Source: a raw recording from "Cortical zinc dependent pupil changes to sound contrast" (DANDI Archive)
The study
The authors play awake, head-fixed mice background sounds of equal mean level but low or high contrast (narrow or wide spread of sound levels), image the auditory cortex and film the pupil. They ask whether contrast affects pupil diameter and whether synaptic zinc in the cortex matters, using the zinc chelator ZX1 and ZnT3 knockout mice.

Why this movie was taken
It is one trial of many, not chosen for its content, from a wild-type C57BL/6J male (AA0310, 45 days old) with no infusion. Two-photon imaging of right auditory cortex, 5 frames/s, 0 to 33.8 s. Virally delivered GCaMP6f (CaMKII promoter, mainly excitatory neurons) brightens as calcium rises with firing. Left: fluorescence, fixed contrast. Right: dF/F against each pixel's 25th percentile in the clip, -10.8% (black) to +143.1% (white); field-wide mottling there can be the brain shifting in depth. Random chords (5-52 kHz, 25 ms each): none 0-4 s, low contrast (50-60 dB) 4-14 s, high contrast (40-70 dB) 14-24 s, none afterwards. The eye is not shown. Authors' motion-corrected copy, smoothed over three frames, borders cropped; scale not recorded; orientation may be rotated or mirrored.

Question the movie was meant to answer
Does fluorescence of cells in this field change during the trial and, if so, where, when, and with any relation to the sound?

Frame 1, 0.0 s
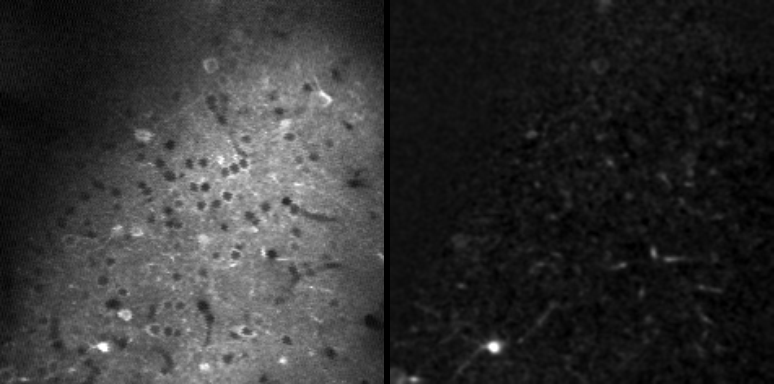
This is a patch of auditory cortex in an awake mouse, where excitatory neurons receive thalamic and local input and excite or recruit inhibition onto one another. When a neuron fires, calcium enters through voltage-gated channels, GCaMP6f binds it and brightens, then fades over hundreds of milliseconds, so the signal lags and smooths the spikes. Some somata appear as rings because the sensor stays in the cytoplasm and out of the nucleus. They sit in a glowing mesh of dendrites and axons; the small dark discs are probably unlabelled or dim somata and nuclei, and the dark branching streaks blood vessels. Elsewhere, mouse auditory cortical neurons adjust their gain to sound contrast (PMC6230796), and synaptically released zinc changes the gain of their sound-evoked responses (PMC5876454); this wild-type, uninfused animal has its zinc signalling intact.

No sound is playing yet, but the cortex is not silent. One soma near the lower edge is already far above its own baseline, with faint dendrites lit around it, which suggests ongoing spontaneous firing. A few thin neurites elsewhere are also raised, while most somata and the neuropil stay near baseline. Any later response to the chords must be judged against this sparse activity, and one trial cannot easily separate evoked from spontaneous events.

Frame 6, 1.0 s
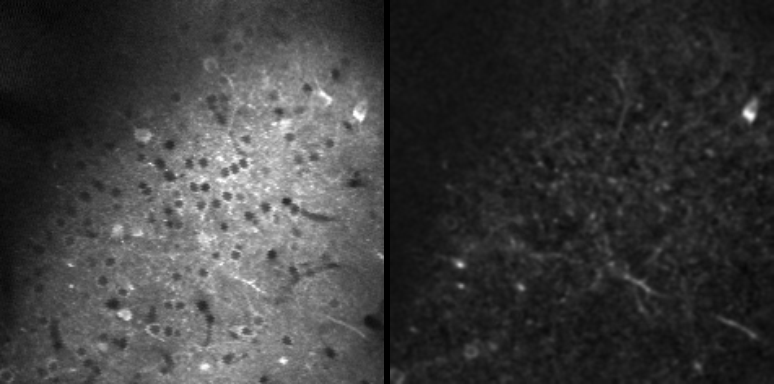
Spontaneous firing is passing from one set of neurons to another, still with no sound. The bright soma near the lower edge loses most of its calcium signal by 0.6 s, about as fast as GCaMP6f fades once a burst ends and calcium is pumped out. Meanwhile a ring-shaped soma on the dim side of the field brightens together with the process leaving it, peaks near 0.4 s and fades. A second soma, cut by the field edge in the lower dim-side corner, peaks near 0.6 s. A soma at the opposite margin then climbs steeply from 0.6 to 1.0 s, and a ring near the lower corner rises with it, so some cells follow one another while others share a bout.

By 1.0 s the neuropil has risen by about a tenth, and branched neurite segments have lit within it. Backpropagating spikes or synaptic input could load the dendrites, and the diffuse rise could be a wave of shared spontaneous input, perhaps linked to arousal or movement. A small depth shift could bring single thin neurites into the plane, but dark vessels and nuclei largely keep their form, so it would not easily brighten the whole field.

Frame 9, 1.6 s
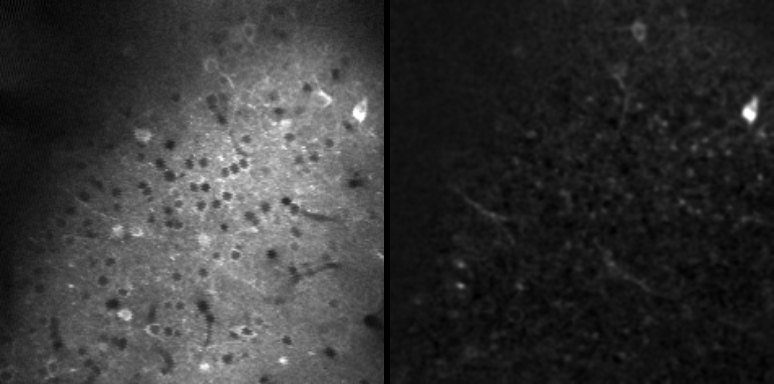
The neuron at the margin keeps firing while the wider rise in neurites and neuropil subsides, still in silence. Its soma stays far above baseline and strengthens through 1.6 s. GCaMP6f would already be fading after one brief burst, so the cell is probably still spiking and bringing in calcium as fast as it clears it.

Elsewhere the neurites take turns. A forked process, probably a dendrite, lights along its length by 1.2 s, is clearest around 1.4 s and dims by 1.6 s. The branched segment near mid-field and the straight process near the lower margin lose their signal over the same time, and the neuropil darkens with them. A ring-shaped soma near the upper edge emerges from 1.4 s, perhaps a newly firing cell.

The shared decline fits the end of a brief bout of spontaneous input, but tissue moving in depth would also swap one set of thin processes for another. The sustained soma is harder to explain that way.

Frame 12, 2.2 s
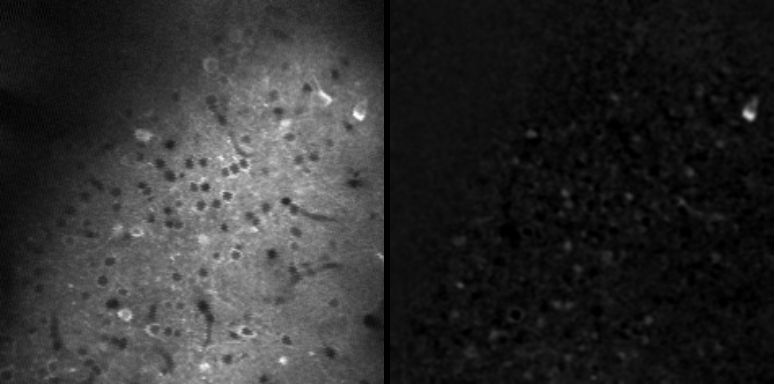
The bout of spontaneous activity appears to be ending, and the neuron at the margin has probably stopped or slowed its firing. Its soma holds most of its signal through 1.8 s, then dims at 2.0 and clearly at 2.2 s, with the tapering end, probably the base of a dendrite, falling further than the cell body. Pumps may be clearing calcium faster from the thinner process, which has more membrane for its volume.

The straight neurites are nearly gone by 1.8 s, the forked process by about 2.0 s, and the neuropil sinks to or below baseline. A fine process instead appears beside a neighbouring bright soma in the raw fluorescence, and a short neurite elsewhere becomes clearer. That exchange favours a small depth shift, which could also contribute to the marginal soma's dimming. The ring-shaped soma near the upper edge fades within about 0.4 s of its peak, while the dark vessels and nuclei barely change, so a brief burst explains it better than focus. Still no sound is playing.

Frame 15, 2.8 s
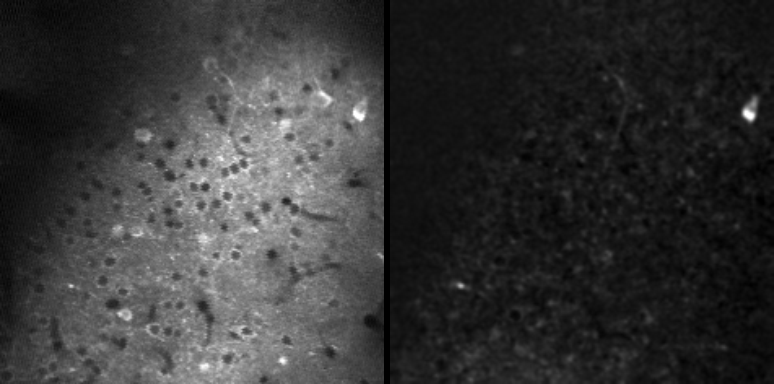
A second, smaller bout of spontaneous activity passes through the field in continuing silence. The neuron at the margin recovers from 2.4 s and is strong by 2.8 s, with the tapering end, probably its dendrite base, refilling too. The neuropil rises by about 7% over the same half-second, a ring near the lower corner brightens briefly around 2.5 s, and a small spot on the dim side, possibly a bouton or a dendrite cut across, climbs with them. Shared input would reload calcium in several cells at once in this way.

A long, curved process, probably a dendrite, emerges near the ring-shaped soma at the upper edge, faint at 2.6 s and clearer at 2.8 s, as it did during the first bout. The fine process beside the marginal neuron's bright neighbour now fades, and the short neurite seen earlier disappears. Dark nuclei and vessels also sharpen slightly, so the tissue is probably drifting back in depth, and focus may add to the marginal soma's recovery.

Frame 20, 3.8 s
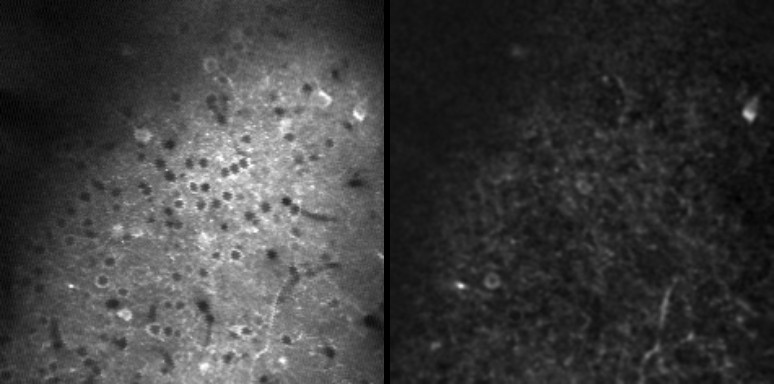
A lull gives way to a third bout of activity before the chords begin. The neuron at the margin loses calcium signal from 3.0 to 3.4 s, probably because its firing slows, while the neuropil falls quiet. Then a ring-shaped soma near mid-field emerges at 3.4 s and is clear by 3.6 s. A second, beside the small bright spot, appears at 3.6 s and strengthens by 3.8 s. Its cytoplasm lights around what had been only a dark disc, so that disc is the nucleus of a labelled neuron, probably starting to fire. The marginal neuron brightens again over the same frames.

The neuropil climbs by roughly 13% with them, and at 3.8 s a long, beaded process, probably a spiny dendrite, lights along its length near the lower margin. The blood vessel it runs beside does not change, and other vessels and nuclei also keep their form, so calcium entry from shared spontaneous input explains this better than a depth shift. Three-frame smoothing might blend sound onset into 3.8 s, but the rise was already clear at 3.6 s.

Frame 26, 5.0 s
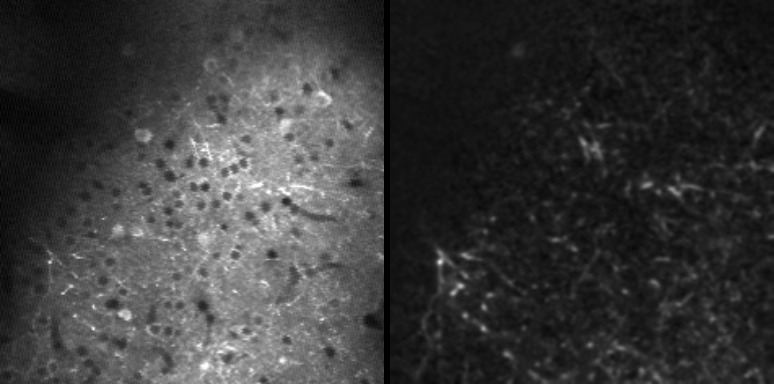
The third spontaneous bout runs into the first low-contrast chords, so activity at sound onset is high but cannot be credited to sound alone. The neuropil peaks at 4.0 to 4.2 s, about 15% above its level in the preceding lull, and has lost only about half of that by 5.0 s. The earlier bouts in silence collapsed within a second, so the chords may be prolonging this one, although its rise began about half a second before them.

Calcium then clears from the cells that led the bout. The marginal neuron decays smoothly from 4.0 to 5.0 s with a time constant near 0.5 s, as GCaMP6f does when firing stops, and sinks into the surrounding glow. The ring beside the small bright spot and the long lower dendrite fade in the same gradual way. Dark vessels and nuclei keep their place and outline throughout, so these cells have not left the focal plane.

Other neurites stay lit: a horizontal group near mid-field from 4.0 s, then a clump above it and a branching arbor at the dim edge. They hold to 5.0 s, so they probably carry repeated activity rather than one brief transient.

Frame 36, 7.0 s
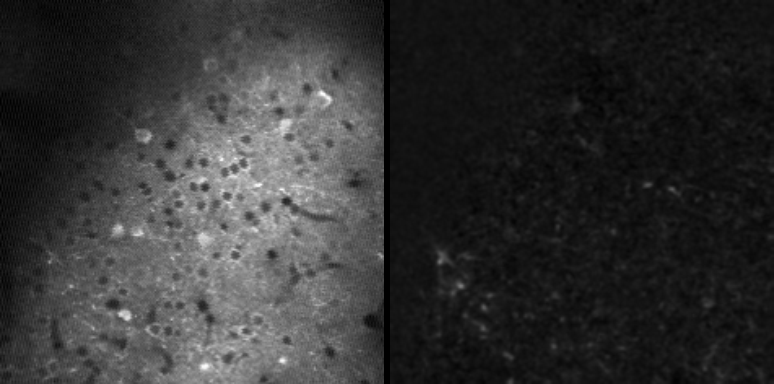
The field quietens during steady low-contrast sound, probably because the large bout winds down, or the neurons adapt, as the chords continue. After a plateau to 5.4 s, the neuropil and fine neurites dim from 5.6 s and lie close to baseline by 7.0 s. The horizontal mid-field neurites and the clump above them hold for about two seconds after sound onset, then fade through 6.6 s in the raw fluorescence as well. The arbor at the dim edge weakens but remains. Dark nuclei and vessels stay sharp and in place over these two seconds, so falling calcium explains the dimming better than movement in depth. Adaptation to the chords and the end of a spontaneous bout would look alike in one trial.

Against that decline, a small ring-shaped soma in the lower field on the brighter side appears at 6.4 s, is clear at 6.6 s and dims by 7.0 s. This fits a brief burst. The chord statistics do not change here, so nothing ties it to a particular sound.

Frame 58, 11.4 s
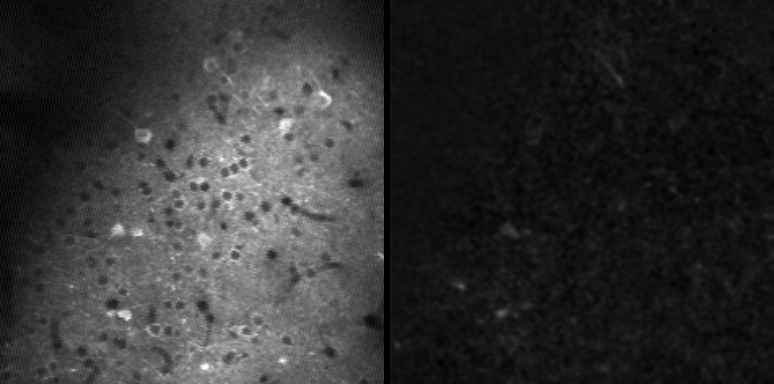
The cortex shows no sustained build-up of activity during constant low-contrast sound. The quiet at 7.0 s was not a settled end: the horizontal mid-field neurites strengthen again by 7.8 s and peak around 8.0 to 8.4 s, when the arbor at the dim edge is also clear and the neuropil is patchily raised by about 2%. The tissue does drift slightly in depth from 7.4 to 8.4 s, since vessels and nuclei soften, and one of the paired bright somata on the dimmer side dims with that drift and recovers as it ends. Its recovery by 9.2 s is therefore probably focus.

From 9 s the plane is steady, so later changes are better evidence of calcium. The horizontal neurites weaken, brighten again near 10.0 s and are almost gone by 11.4 s, and a bright spot beside the arbor swells at 10.0 s and falls back, as intermittent input or firing in those processes would do. By 11.4 s a small structure lights beside a bright lower soma, and a fine process reappears near the upper edge. With chord statistics unchanged, none can be tied to the sound.

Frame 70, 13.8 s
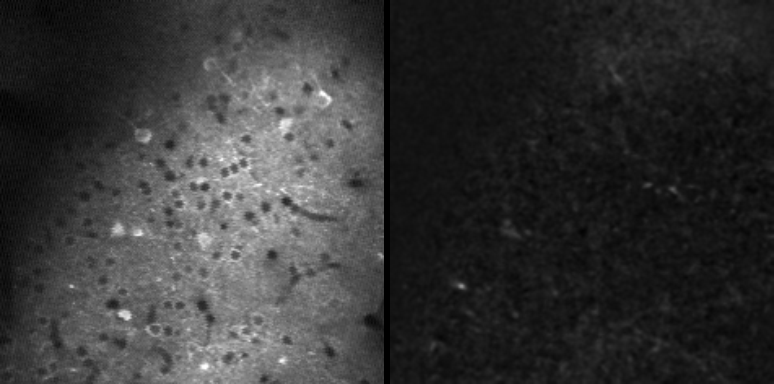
Activity in single processes comes and goes late in low contrast, with no clear new firing in a cell body. The horizontal mid-field neurites, nearly absent at 11.4 s, re-emerge from 11.8 s, strengthen to about 13.0 s and dim only slightly by 13.8 s. Vessels and nuclei hold the same form throughout, so the tissue is steady and calcium in these neurites probably rises again, through recurrent input or repeated firing of the cells they belong to. The chord statistics do not change, so nothing singles out a particular sound.

Near the upper edge, a long curved process, probably a dendrite, comes and goes, clearest at 13.4 s, while a diffuse glow rises around it from 13.0 s. Shared synaptic input could raise neuropil calcium there.

The paired soma stays modestly raised, and the spot near the dim edge persists for over two seconds, so it probably needs repeated calcium entry. The structure beside the lower soma is lost by 11.8 s. The field as a whole stays within about 3% of its quiet level, so high contrast will arrive on a fairly quiet baseline.

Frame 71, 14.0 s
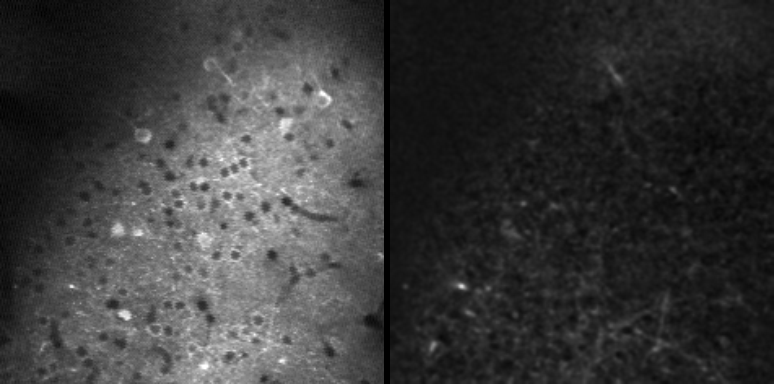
The neuropil brightens just as high contrast begins, in a plane that is nearly still. Between 13.8 and 14.0 s the field gains about 4%, and fine neurites light across the lower field, including long crossing processes near the lower margin, probably dendrites, where one also appeared around the first sound onset. The process beside the upper ring-shaped soma becomes distinct in the raw fluorescence too, and the spot near the dim edge brightens. Dark vessels and nuclei keep their outlines, so calcium entry, probably from input shared by many neurons, explains this better than refocusing, although a movement of a micrometre or so could still swap single thin neurites. The horizontal mid-field neurites fade slightly meanwhile.

The timing fits a response to the step, because auditory cortical neurons can answer within tens of milliseconds and smoothing blends in the next frame. A spontaneous bout that happened to fall here would look the same, since such bouts also arose in silence. The paired soma is slightly brighter, with no clear new somatic firing.

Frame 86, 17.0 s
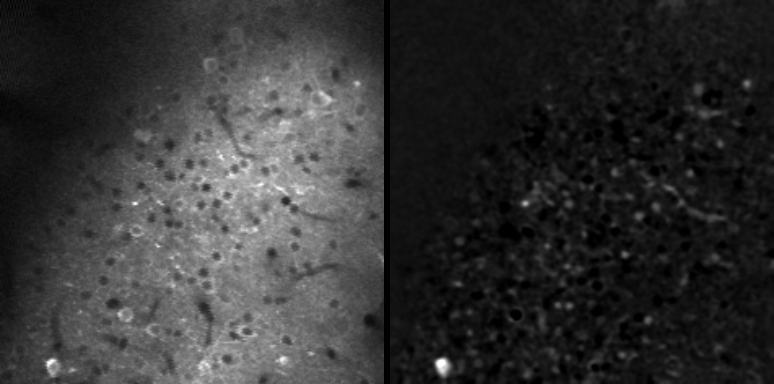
The neuropil rise at the contrast step is brief, two neurons then probably fire, and a large depth shift ends the interval. The neuropil peaks at 14.2 to 14.4 s, about 7% above its level before the step, as do the spots near the dim edge, then falls back by about 15.8 s. The plane is steady over this time, so an onset response followed by adaptation fits, as does a spontaneous bout.

At 15.0 s a ring-shaped soma in the lower field lights together with a process, probably its dendrite, then dims by 16.0 s and partly recovers at 16.4 s, as repeated bursts would do. A soma at the lower dim-side corner emerges by 15.6 s and climbs steeply, to about double its resting fluorescence by 16.4 s. Neighbouring somata and vessels hold their form meanwhile, so calcium entry from sustained firing explains it better than focus. Both peak a second or more after the step, so neither is clearly evoked.

Between 16.6 and 17.0 s the paired somata vanish from the raw fluorescence and different vessel segments appear, so the brain has moved, probably with the animal. The trial's pupil record widens over these seconds too, from 174% to 202% of its pre-sound radius in successive two-second means. The corner soma is brighter still, but focus may now contribute.

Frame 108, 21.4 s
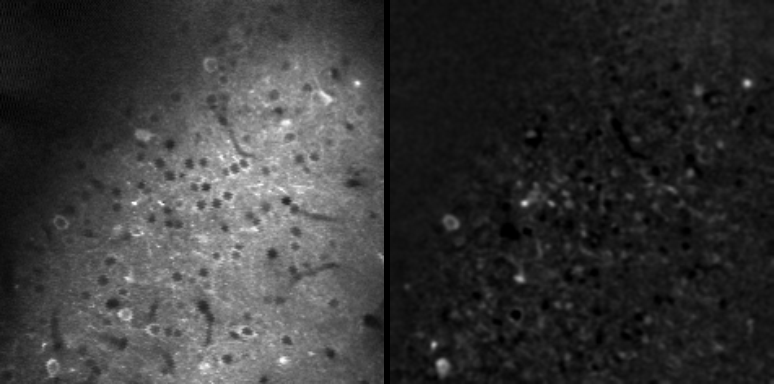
The brain stays displaced in depth for about four seconds of high contrast, while one neuron in the lower dim-side corner keeps firing strongly and then slows. Vessels and nuclei differ most from the earlier plane near 17.4, 19.4 and 20.0 s, return partly near 18.2 and 19.0 s, and recover steadily by 21.4 s. Meanwhile the pupil record widens from 202% to 266% and then 312% of its pre-sound radius in two-second means, so the animal is probably becoming aroused or moving. In other mice, movement shifts the brain by several micrometres (PMC7318612). The mean neuropil signal stays low throughout, so a change of plane alone need not brighten the field.

The corner soma stays very bright to about 20.4 s, then falls by 21.4 s to a ring with a visible nucleus. It keeps its outline while a neighbouring ring-shaped soma barely changes, so calcium being pumped out is likely, though the plane's return at the same time may contribute. The curved mid-field streak follows a blood vessel leaving and re-entering the plane, not a neurite.

A ring-shaped soma at the dim edge emerges by 18.2 s, weakens near 20.8 s, and is clearest at 21.2 to 21.4 s, where firing and focus are hard to separate. The compact bright spot near the upper bright-side soma peaks around 20.0 s and dims.

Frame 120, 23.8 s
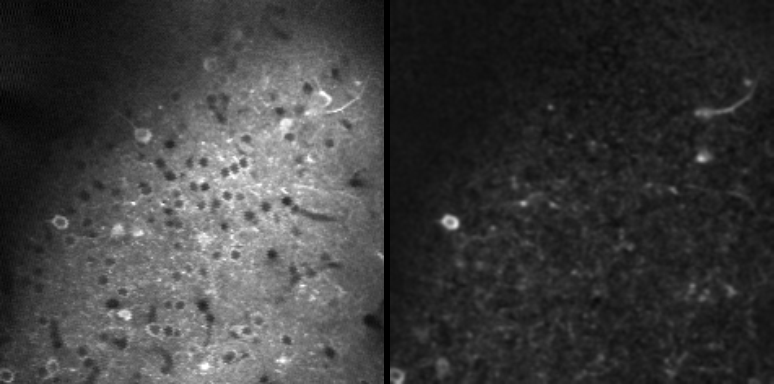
One neuron at the dim edge probably fires repeatedly late in high contrast, as the tissue returns toward its earlier depth. Its ring-shaped soma gains calcium signal with small setbacks from 21.8 s and is strongest at 23.8 s, while its outline stays intact and the mottling calms. Calcium entry outpacing clearance now explains it better than focus, though nothing in the chord statistics changes.

A long curved process beside the upper bright-side soma emerges by 21.8 s, peaks near 22.2 s and stays dimmer to 23.8 s. It sweeps past the earlier bright spot without joining it, so the spot is a separate compact structure, perhaps a dendrite cut across. A soma below the process brightens from 22.2 s in two surges, near 22.6 and 23.4 s, as two bursts would, and starts to decline by 23.8 s. The vessel fades and the horizontal neurites return over the same time, so refocusing may help to reveal these structures.

The corner neuron rebrightens slightly to 22.4 s and falls from 22.6 s, so a short second spell of firing followed its first decline. At 23.8 s a soma cut by the field edge beside it begins to light, the same cell that brightened in the first second of silence, while a dim-side soma shows its nucleus and a fine process.

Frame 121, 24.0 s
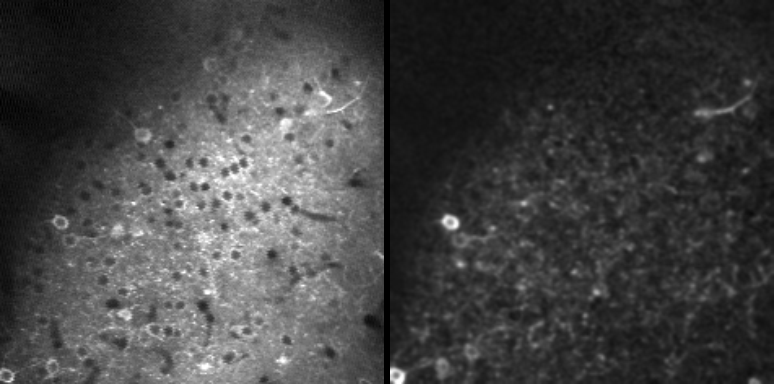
Activity surges across the field just as the chords stop. The neuropil gains about 5% between 23.8 and 24.0 s, and several cells brighten within the same frame. The soma cut by the edge of the lower corner rises most, in raw fluorescence too, the corner neuron beside it starts to reload, and a third ring emerges near them. A small ring-shaped soma and its process light beside the dim-edge neuron, as they did early in the first silence, so this cell is probably firing again. The dim-edge neuron brightens further, continuing a rise that began during the chords.

The tissue begins to drift in depth at the same moment, but only modestly: vessels and nuclei soften slightly, and the horizontal mid-field neurites hardly change. The soma below the long curved process loses signal, yet it had started to fall just before offset and does so gradually, as calcium clearance would.

This is the third neuropil rise around a sound transition, which makes a link to sound or arousal more plausible. The edge cell had begun to light at 23.8 s, so not everything waited for silence, but smoothing can account for most of the slight neuropil rise in that frame.

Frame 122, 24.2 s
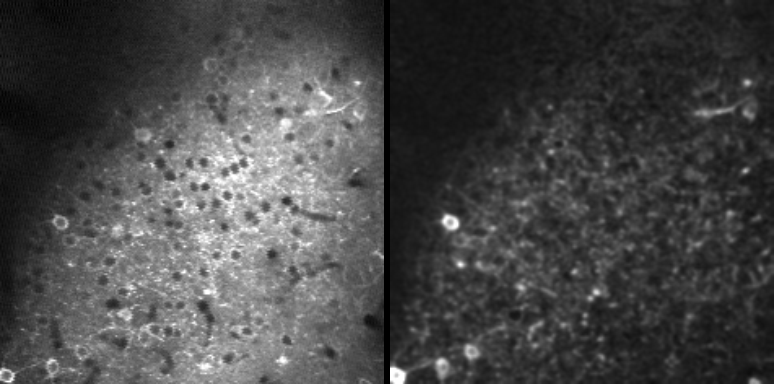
A group of neurons probably fires in the first moments of silence, while the neuropil reaches its highest level of the trial. In the lower dim-side corner the edge cell, the corner neuron and a third ring all climb clearly by 24.2 s, in raw fluorescence too, with thin processes lit between and beside them. Beyond the far end of the curved upper process a ring appears in the place of the marginal neuron that fired through the first silence, so that cell has probably become active again. The small soma beside the dim-edge neuron holds its signal. Offset responses are known in mouse auditory cortex (PMC6610078) and would be fast enough, but the corner cell was active during the chords and the edge cell was already rising at 23.8 s, so silence may not have started it all.

The tissue is still drifting in depth: vessels and nuclei soften further, the curved upper process shortens, and a short straight neurite emerges in the lower field. The neuropil rises a further 3 to 4%, more than such a drift would explain, so input shared across the field is likely. The dim-edge neuron is slightly brighter, with no distinct offset change of its own.

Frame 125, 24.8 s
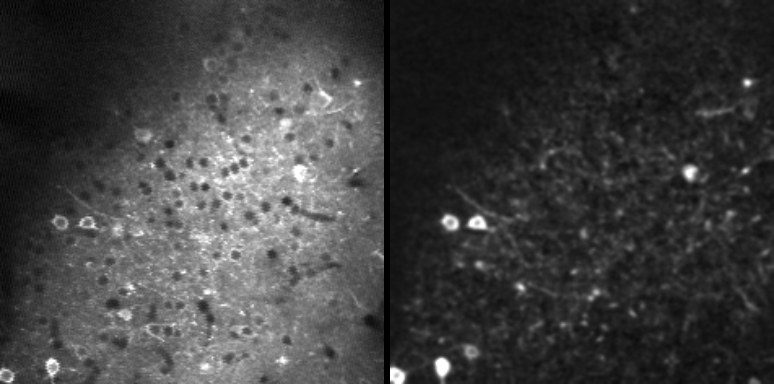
Two more neurons join about half a second into silence, while the neuropil quietens. A triangular soma beside the dim-edge neuron, shaped like a pyramidal cell, is faint at 24.4 s and very bright by 24.8 s, along with a short process at its base. A soma on the brighter side, already rising with the field, climbs steeply over the same frames. Their rise against falling neuropil suggests calcium entry in individual cells rather than one field-wide input. Both could be delayed offset responses, but one trial cannot exclude spontaneous firing.

Focus may contribute, since a long fine process appears near the triangular cell and another neurite emerges near the bright-side margin, as the curved upper process fades. Vessels and most neighbouring somata hold their form, however, so the shift seems modest.

The first responders now separate. The marginal neuron, the edge cell and the third corner ring all peak near 24.4 s and are falling by 24.8 s, so their bursts were brief. The corner neuron between the edge cell and that ring keeps climbing, and the dim-edge neuron stays strongly raised.

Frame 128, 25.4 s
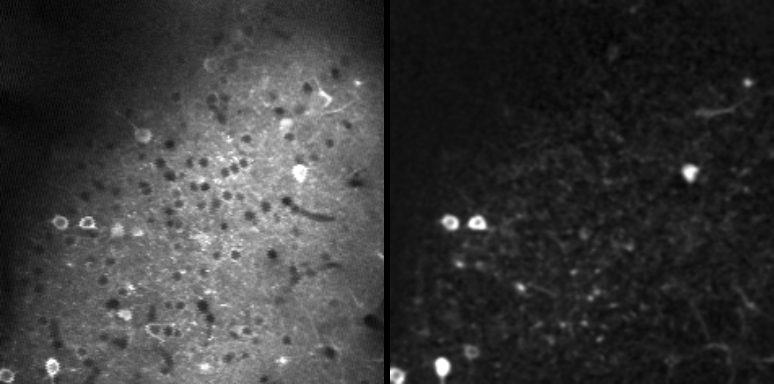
Four neurons keep their calcium high more than a second into silence while the neuropil around them goes quiet. The triangular cell, its dim-edge neighbour and the bright-side soma hold near their 24.8 s levels, and the corner neuron is at its peak around 25.0 to 25.2 s. GCaMP6f would already be fading after a single brief burst, so these cells are probably still spiking. The edge cell and the third corner ring instead lose about a third of their signal between 24.8 and 25.4 s. Sustained firing as the neuropil darkens, steadily since 24.4 s, strengthens the case for cell-by-cell activity over one shared input. It weakens a brief offset response as the full explanation, since the activity outlasts the transition.

The tissue also remains slightly off its earlier depth. The long fine process near the triangular cell is almost gone by 25.2 s, while a dim-side soma regains its thin process and a branching neurite, probably a dendrite, emerges in the lower field by 25.4 s. Vessels and nuclei change little from 24.6 to 25.4 s, however, so most of the neuropil's decline is probably falling calcium.

